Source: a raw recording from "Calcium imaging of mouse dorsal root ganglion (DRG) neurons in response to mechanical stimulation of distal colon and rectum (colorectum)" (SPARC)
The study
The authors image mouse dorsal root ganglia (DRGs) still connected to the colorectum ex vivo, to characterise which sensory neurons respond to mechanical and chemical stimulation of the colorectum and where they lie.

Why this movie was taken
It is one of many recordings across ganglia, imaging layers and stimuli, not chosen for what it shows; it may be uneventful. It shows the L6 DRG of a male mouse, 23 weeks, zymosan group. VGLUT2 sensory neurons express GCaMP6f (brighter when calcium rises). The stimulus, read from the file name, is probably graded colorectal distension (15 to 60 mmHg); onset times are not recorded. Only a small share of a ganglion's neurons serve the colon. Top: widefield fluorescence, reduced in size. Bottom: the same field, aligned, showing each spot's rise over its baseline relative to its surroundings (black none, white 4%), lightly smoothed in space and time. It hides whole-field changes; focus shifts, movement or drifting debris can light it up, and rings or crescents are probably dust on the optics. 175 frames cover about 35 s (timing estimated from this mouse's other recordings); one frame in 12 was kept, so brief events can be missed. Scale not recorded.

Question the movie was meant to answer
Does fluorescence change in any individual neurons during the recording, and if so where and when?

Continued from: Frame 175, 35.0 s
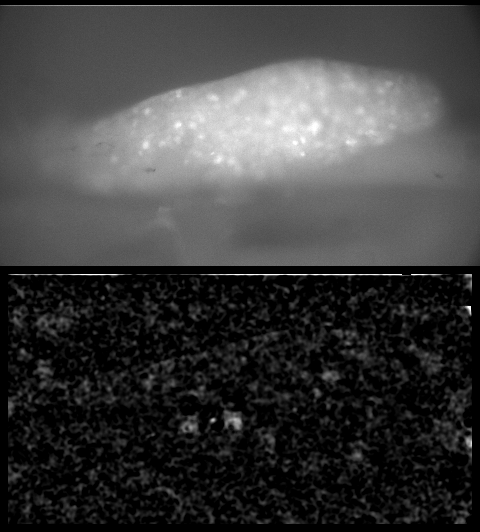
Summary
The L6 ganglion houses pseudounipolar sensory neurons. Spikes from pelvic endings can invade the soma, open calcium channels and brighten GCaMP6f, which dims as calcium is cleared. Most neurons stayed quiet over 35 s. The tissue was pulled four times, from about 6.2, 12.7, 19.2 and 25.6 s, and released near 11.2, 17.6, 24.2 and 30.7 s. Each hold lasted about 5 s, and displacement grew roughly 1:2:3:3. That matches the 15, 30, 45 and 60 mmHg steps of 5 s used in such preparations (PMC6513768), and two other distension recordings of this ganglion show the same timing, so graded distension is the likely cause.

A few single somata probably fired. One margin neuron burst during every pull: near 7.6, 9.7 and 11.1 s, 13.7 and 15.0 s, faintly at 20.5 s, and at 27.0 s. A second margin neuron fired once, at 7.0–8.9 s. A mid-ganglion neuron rose briefly near 21.7 s, then from 23.3 s to a peak at 24.5 s, and had faded by about 26 s. A right-hand neuron stayed up, unevenly, from 28.8 to 31.0 s and faded by 32.6 s. A tiny mid-ganglion spot at 33.0–35.0 s is doubtful. Most other map changes followed displacement or dust.

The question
Yes, in a few individual neurons, weakly and without synchrony. The repeating margin neuron is the best evidence for a response to the stimulus: its bursts come at one fixed place on the tissue, rise and fall while displacement is steady, and are absent before the first pull and in the rests. A spot at the same place also brightens in other recordings of this ganglion, with distension and with mucosal flow. The single margin flash and the mid-ganglion transient are equally clear as events, but the latter is not timed to the pulls. The right-hand neuron, active mainly in the last pull, comes next. The faint margin burst at 20.5 s and the late spot are tentative. Movement and sparse sampling could hide or mimic weak events, and with neither pressure nor tracing recorded, no cell is firmly colonic.

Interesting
1. One margin neuron signalled in all four pulls but only in short bursts, usually about a second after onset, then fell quiet while the hold continued. It could be an adapting low-threshold afferent or, given the flow recording, a muscular-mucosal one. Confidence is moderate for a link to stretch and low for the class, because its response varies between recordings. Repeated steps with synchronised pressure at full frame rate, plus colonic retrograde tracing, would test this.

2. The mid-ganglion neuron began its main transient late in a hold, before release, and peaked after it; a spot at its place is also active between pulls in another recording. Irregular or spontaneous firing is likelier than a response to deflation. Confidence is moderate for firing and low for its cause. Long recordings without distension, with tetrodotoxin on the nerve to block spikes arriving from the periphery, would test it, allowing for resistant sodium channels.

3. The right-hand neuron rose clearly only in the last pull and faded after release. It could be a high-threshold afferent recruited late, or one sensitised in this zymosan-group animal. Confidence is low, with one weak response and no control here. Randomised step order in zymosan and saline mice would separate threshold from order and from inflammation.

